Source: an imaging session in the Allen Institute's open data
# Somatostatin cells that barely answer new pictures, and one that does

For an hour, a mouse watched eight photographs it had never seen before, and fifteen of sixteen somatostatin cells in a patch of its primary visual cortex hardly stirred. The sixteenth answered three of the pictures with large, dependable bursts. Then a film came on, and at its best moments the quiet cells responded about twenty times more strongly than they had to their best picture. Two of them outdid the cell that had dominated the hour.

So this source of cortical inhibition worked in two regimes within one sitting. Under new, flashed pictures its activity was faint, selective and concentrated in one neuron. Under the film it was strong and shared, and it surged and collapsed across the whole patch, sometimes in half a second.

## The cells and the experiment

Somatostatin (Sst) cells are inhibitory neurons that mainly contact the dendrites of pyramidal cells, the excitatory majority of the cortex. Other work has established two controls on them. Their excitatory synapses start weak and strengthen during a train of spikes, so they supply delayed inhibition when the local network stays active (Stachniak et al., 2023). They are also inhibited by a second class of interneuron, the VIP cells. Experience shifts this balance. In the task used here, VIP cells are driven by new pictures and suppressed by familiar ones (Garrett et al., 2020). In layer 4, Sst cells respond far more to a familiar grating than to a new one (Hayden et al., 2021).

This Allen Institute recording followed Sst cells 275 micrometres deep, probably in lower layer 2/3, in a 200-day-old male mouse. A calcium indicator made the cells brighten when active, and responses are given as a percentage of resting brightness. That brightness is mostly background in the eleven dimmest cells, so their percentages are several times too low, although comparisons within a cell are unaffected. Ten of the sixteen had a recognisable cell body. The other six may be dendrites or cells just out of focus, although all are called cells below.

A picture flashed for 250 milliseconds every 750 milliseconds and repeated until another replaced it. Licking after a change earned water, and an occasional flash was left out. The mouse had learned the task with other pictures, and this was its first day with these. After the task came five minutes of grey screen and ten showings of a 30-second film, which by the usual protocol it had seen on earlier days.

The mouse performed no better than guessing. It licked after 28 of 284 changes, or 10%, and after 8% of the repeats shown when a change could have come. It once went 14 minutes without a lick, and ran only 7% of the time. These are mostly the responses of a still animal that tried for water intermittently.

## The film recruits cells that the pictures leave almost idle

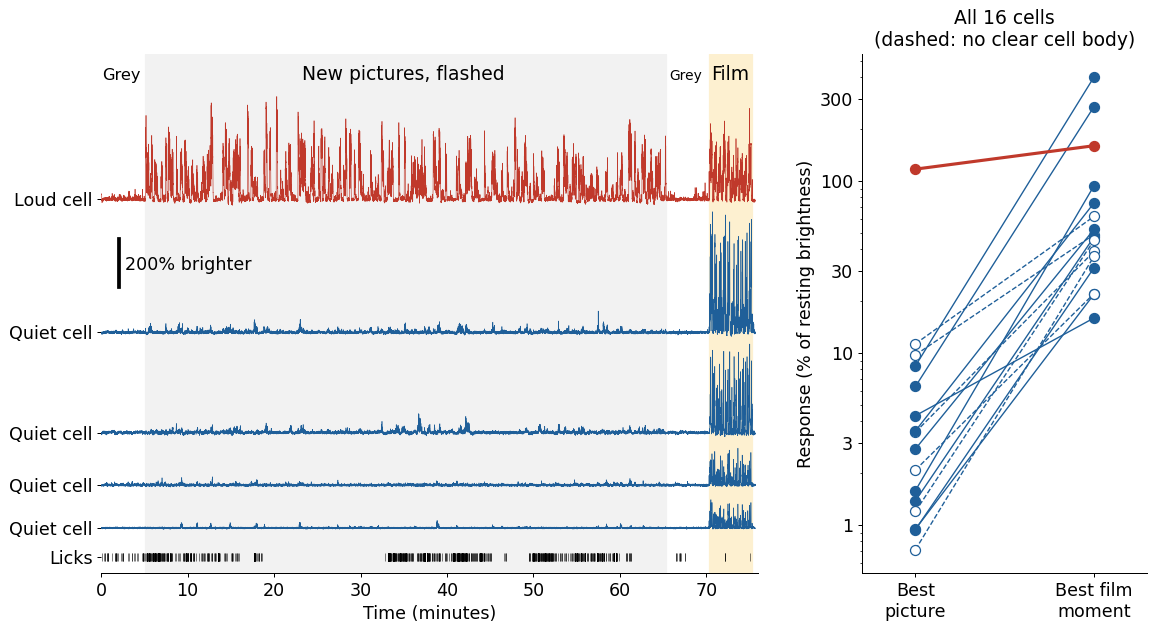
Among the fifteen quiet cells, the median response to the best picture was 2.8%, and none exceeded about 11%. The median response at the best moment of the film was 47%. Cell by cell, the film won by a factor of 4 to 59, with a median of 23, or 33 among those with clear cell bodies. A film offers more chances to suit a cell than eight pictures do, but the best of eight random moments still won about tenfold. One neuron went from 8% to about 400%. Even the two cells least taken with the film fired strongly in one scene on some showings. The surrounding mesh of Sst fibres, which samples many more neurons, showed the same contrast: it averaged 0.3% above rest during the task and 5.7% during the film.

Arousal does not explain the gap. With the mouse still and its pupil in the same size range, the quiet cells averaged 0.7% during the task and 17% during the film. Nor did the cells simply wake up late in the session, because they were silent on the grey screen just before the film.

Duration probably explains part of it. A film keeps pyramidal cells firing for seconds, which suits synapses that strengthen with use, whereas a flash ends just as those synapses get going. Yet over the same third of a second allowed for a flash response, the film's fastest rises from near rest were still about seven times larger.

Novelty is the other likely contributor: VIP cells excited by the new pictures could be holding Sst cells down. That would leave pyramidal dendrites freer to respond, and perhaps to change, while something unfamiliar is on view. This session cannot prove it. No VIP cells were recorded, no familiar pictures were shown, and the film differs from the pictures in motion and continuity as well as familiarity. The indicator also under-reports sparse firing, so the ratio of spikes may be well below the ratio of brightness.

## One cell escapes

The loud cell brightened by 117%, 92%, 69% and 35% for four of the pictures, and by 6% or less for the other four. It gave a detectable response on 93 to 97% of the flashes of its three favourites. Its signal decayed slowly enough that successive responses piled up into a plateau lasting as long as the picture kept returning. This single neuron supplied 84% of the summed signal of all sixteen cells during the task, or about 60% counting only the rise at each flash, against 22% during the film.

It was not just a better reporter of calcium. Its film peak of 160% was below the 270% and 400% of two similarly bright cells that barely answered the pictures. What set it apart was that a still flash drove it nearly as well as the film did. Whatever keeps the others quiet therefore does not silence every labelled cell.

Its identity is a guess. It could be an Sst subtype with stronger fast excitation or weaker VIP input, or the pictures may happen to fit its receptive field unusually well. It might not be an Sst cell at all. This mouse line also labels some fast-spiking parvalbumin cells, in young mice about 2 to 3% of labelled neurons in layer 2/3 of this area and 6 to 10% in most other layers and areas (Hu et al., 2013), and parvalbumin cells favour new stimuli (Hayden et al., 2021). Against that reading, the loud cell was no quicker than the rest, and it all but ignored half the pictures, whereas parvalbumin cells are usually broadly tuned.

## The faint responses still identify the picture

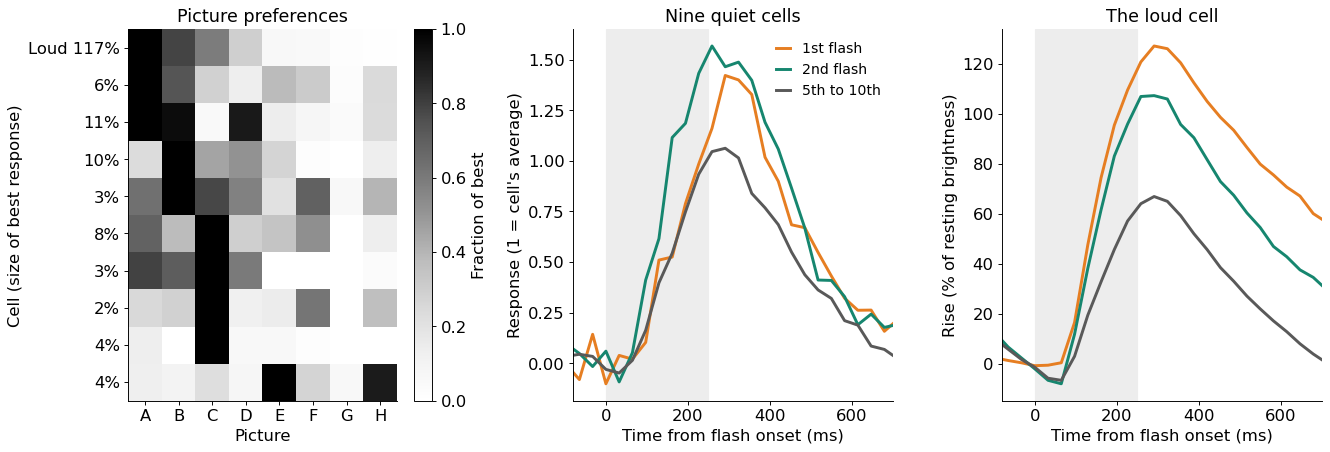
The quiet cells were not indifferent to what was shown. All of them distinguished among the pictures beyond chance. Nine had best responses above 2%, large enough to describe in detail. These nine, five of them with clear cell bodies, are the quiet cells meant in the results on timing, eye position and fading. One answered almost only picture C. Another preferred E and H, which the loud cell ignored. Picture G drove essentially none of them.

From a single flash, the fifteen quiet cells together identified the picture 41% of the time in held-out stretches of the session, against 12.5% by chance. The loud cell alone managed 31%, and all sixteen 49%. Together, the faint signals thus said more about the picture than the one large signal did. The likeliest basis is that each Sst cell samples its own set of pyramidal cells and inherits their bias.

Responses typically reached half their height about 150 milliseconds after the flash began, and peaked near its end or just after. For their best pictures, cells ranged from about 120 to 215 milliseconds, and these differences repeated across separate halves of the trials. But there was no fixed firing order. One neuron reached half height at about 70 milliseconds for one picture and 160 for another, so timing seems to depend on which inputs a picture recruits.

When a flash was left out, no cell gave a clear response, and the signals simply continued to decay. The cells also showed no consistent difference between changes the mouse licked to and changes it missed, though 28 possibly lucky successes make a weak test.

## After a change, the quiet cells answer the second flash best

Many cortical neurons respond most to the first flash of a different picture and less to its repeats. The loud cell did so. Allowing for signal left over from earlier flashes, which exaggerates the drop in the figure, its response fell from 123% on the first flash to 88% on the fifth to tenth.

The quiet cells, taken together, responded best to the second flash. Their response to the first was 15% smaller, and the shortfall lay mostly in its opening phase: between 90 and 200 milliseconds it was only 58% of the second. They reached half height at 180 milliseconds on the first flash, 136 on the second and 155 on later ones. Nearly all were slower on the first flash than on the second, typically by about 30 milliseconds in those with clear cell bodies, and the 95% interval for the pooled delay was about 20 to 70 milliseconds. The loud cell showed no such lag, at 149 and 151 milliseconds.

A delay of about 30 milliseconds remained when the mouse did not lick. Leftover calcium priming the indicator is an unlikely cause. First flashes were slow even when the preceding picture had also driven the cell, and repeats were fast even after the long gap of an omitted flash.

A change did not open a gap in Sst activity. For its first 200 milliseconds, the response to a changed picture matched the response to the repeat before it, and then it climbed higher. The extra activity that a change brought thus arrived late on the first flash and promptly on the second.

Over the next few seconds the pooled response fell by about a third from its second-flash peak, but individuals diverged. Two cells lost roughly half or more of their first response. Two others grew, from 3.9% to 6.8% and from 1.5% to 3.9%.

One plausible mechanism is that a change briefly excites VIP cells, which offset the fresh excitation at first. Another is that the particular synapses carrying a picture need one presentation to strengthen, and stay strengthened for a second or so. Both are conjectures, since the inputs were not recorded.

## What looks like engagement follows eye position

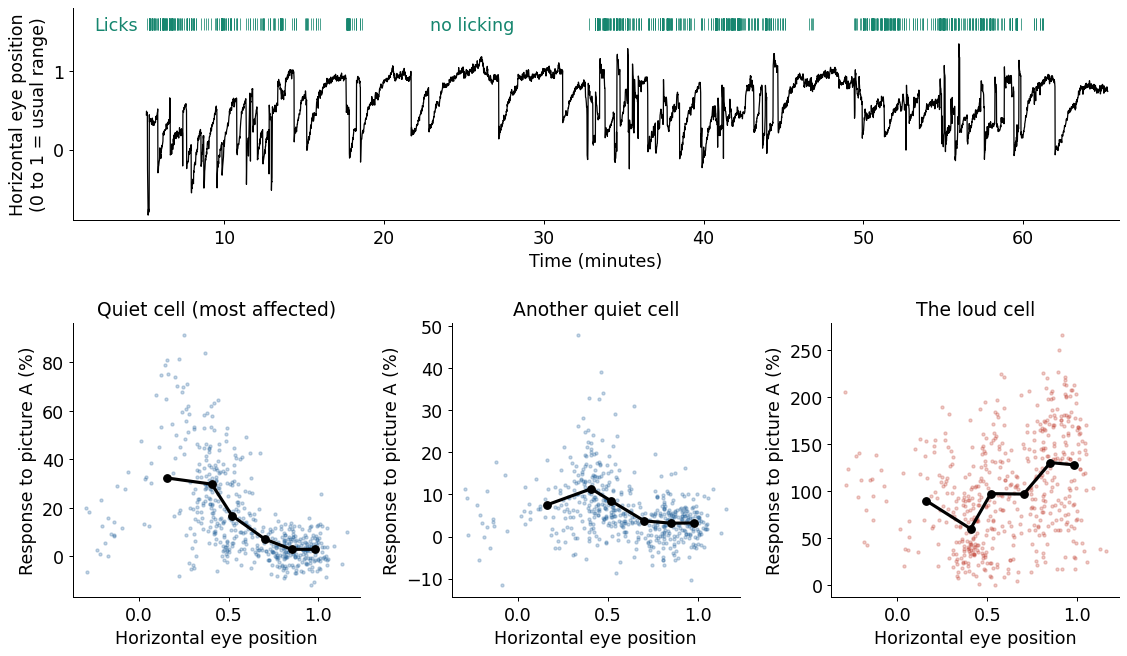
The quiet cells responded about 30% more strongly within 15 seconds of a lick than at other times. It would be natural to conclude that engagement turns up Sst inhibition. The eye suggests another account. It drifted slowly in one horizontal direction and was reset by quick jumps. When the mouse stopped licking, the jumps became rare and the eye lingered at the far end of its drift, so the pictures fell on a different part of the retina.

The effect could be large. One quiet cell, possibly a dendrite, answered picture A with 32% when the eye was near its reset position and 3% when it had drifted. A clear cell body fell from 9% to 3%. These differences persisted within periods of licking and with pupil size allowed for. The loud cell went the other way for the same picture, from 80% to 124%, but pupil size accounted for most of that rise.

In seven of these ten cells, eye position predicted about 5 to 25% of the variation between held-out flashes. Across the ten, its median share was about 6%, against 2% for pupil size, licking and running together. Once eye position was allowed for, the apparent benefit of engagement shrank to about 5%, although anything from a small loss to a 25% gain remains possible.

The likeliest mechanism is that the drift slides each picture across the cells' receptive fields, which would explain why a cell could lose much more of its response to one picture than to another. But in the quiet cells drift almost always meant a loss, so a change of brain state that accompanies it may contribute.

## An hour of exposure does not bring the response up

If novelty holds Sst cells down, some 500 to 670 flashes of each picture might be expected to release them. There was a hint of this at the start: the quiet cells' responses roughly doubled between a picture's first run of flashes and its fourth or fifth. But that rests on few runs during which the eye was moving widely, and it did not last.

In the final 20 minutes of the task the quiet cells responded 36% less than in the first 20, with a 95% interval of 24 to 47%. Most of the nine declined. The loud cell lost 20% and the surrounding fibres 30%. Growing drowsiness is a poor explanation, because the pupil was larger late in the task and the mouse spent the same share of time near licks. The eye did sit further along its drift, however. With eye position and arousal allowed for, the decline was about a quarter, and clear in only three of the nine. Most cells did not dim, which argues against bleaching, but the field slid about 13 micrometres sideways and several cells grew up to a third brighter against their background, so the focus may have shifted.

What remains of the decline may reflect habituation of the excitatory cells that feed them. The firmer result is the absence of a rise. Whatever produces the strong Sst responses to familiar stimuli reported elsewhere, it did not take hold in this hour. It may need days, sleep, or a more attentive animal.

## During the film, the cells surge and shut down together

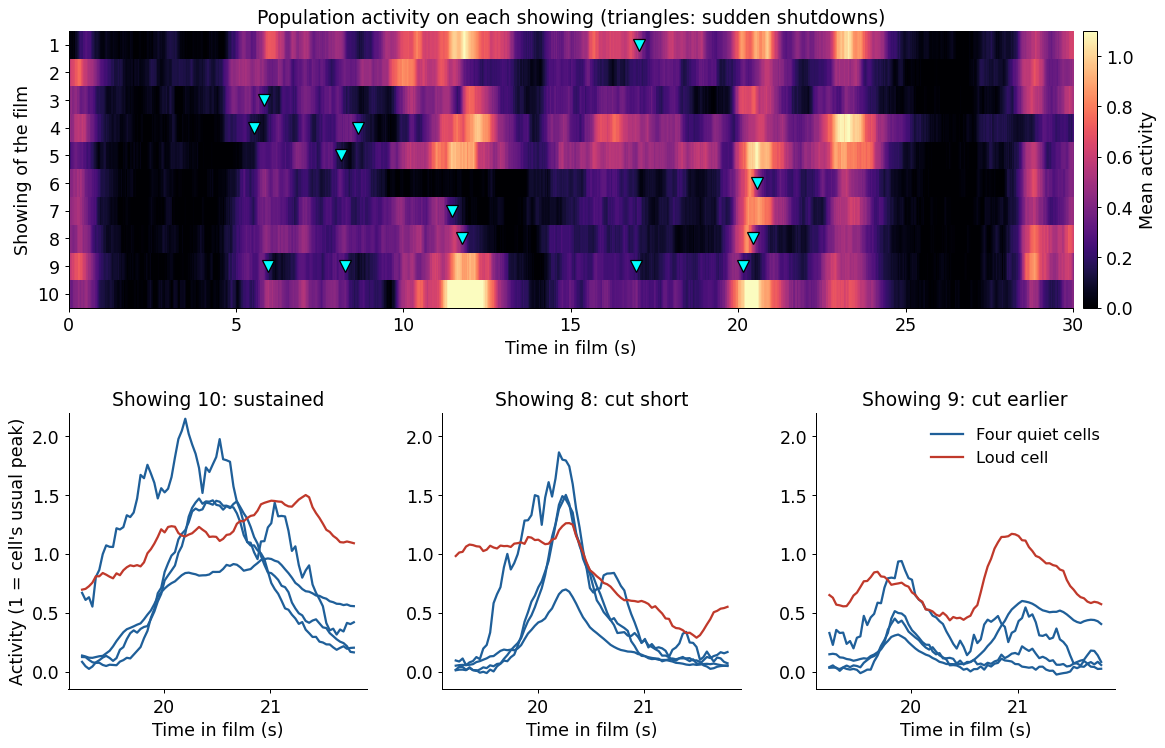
Every cell followed the film repeatably, with a median correlation of 0.63 between showings. Cells peaked at different moments but shared a broad outline, including two stretches of two to three seconds when the population fell almost silent with the film still playing. The film responses of cells less than 100 micrometres apart were more alike than those of cells over 250 micrometres apart, with correlations of 0.49 and 0.31. That trend was not reliable among clear cell bodies alone, and may partly reflect pieces of the same neuron.

Departures from the usual response were shared regardless of distance, with correlations of 0.45 for near pairs and 0.42 for far ones. The scene about 12 seconds into the film drew almost nothing on the sixth showing and the film's largest response on the tenth, just as the eye had jumped and the pupil widened. Activity tended to be higher when the pupil was wider than usual for that scene, with a correlation of 0.43, and this held without the one showing in which the mouse ran. Pupil size and eye position nevertheless left most of the shared fluctuation unexplained.

Some of it was abrupt. Thirteen times in five minutes, population activity fell by a median of 70% within half a second, at a moment when it held up on other showings. Cells varying independently would have produced about one such event. Activity stayed low for a median of 0.8 seconds and for as long as 2.5. When a shutdown was identified in one half of the field, the other half also fell in 31 of 34 cases. The loud cell usually fell too, and the surrounding fibres did in all thirteen. None coincided with a blink, an eye jump, running or more than slight movement of the brain.

Equally abrupt joint rises were about as common. The shutdowns therefore look like the downward extremes of a shared input that swings both ways, and they need not be a separate off state. One candidate for its source is the coming and going of a 3 to 5 hertz rhythm that reduces visual responses in the cortex of awake mice (Einstein et al., 2017). Fluctuating VIP activity is another. Both are guesses, and telling them apart would need electrical recording or a view of the other cell types.

## What this adds up to

In this one mouse, strong Sst activity was not an automatic result of seeing something. New still pictures drew a small, picture-specific response that was quickest and largest on the second flash after a change, varied with where the eye pointed, and weakened somewhat over the hour. One cell was exempt from the general quiet, so an average over the population would mostly have described that neuron. The film revealed how much capacity the others held in reserve, and showed that their activity can rise and lapse across several hundred micrometres of cortex at once. Whether novelty, brevity or lack of motion kept them quiet is the main open question, and the same cells' responses to familiar flashed pictures would go far to settle it.

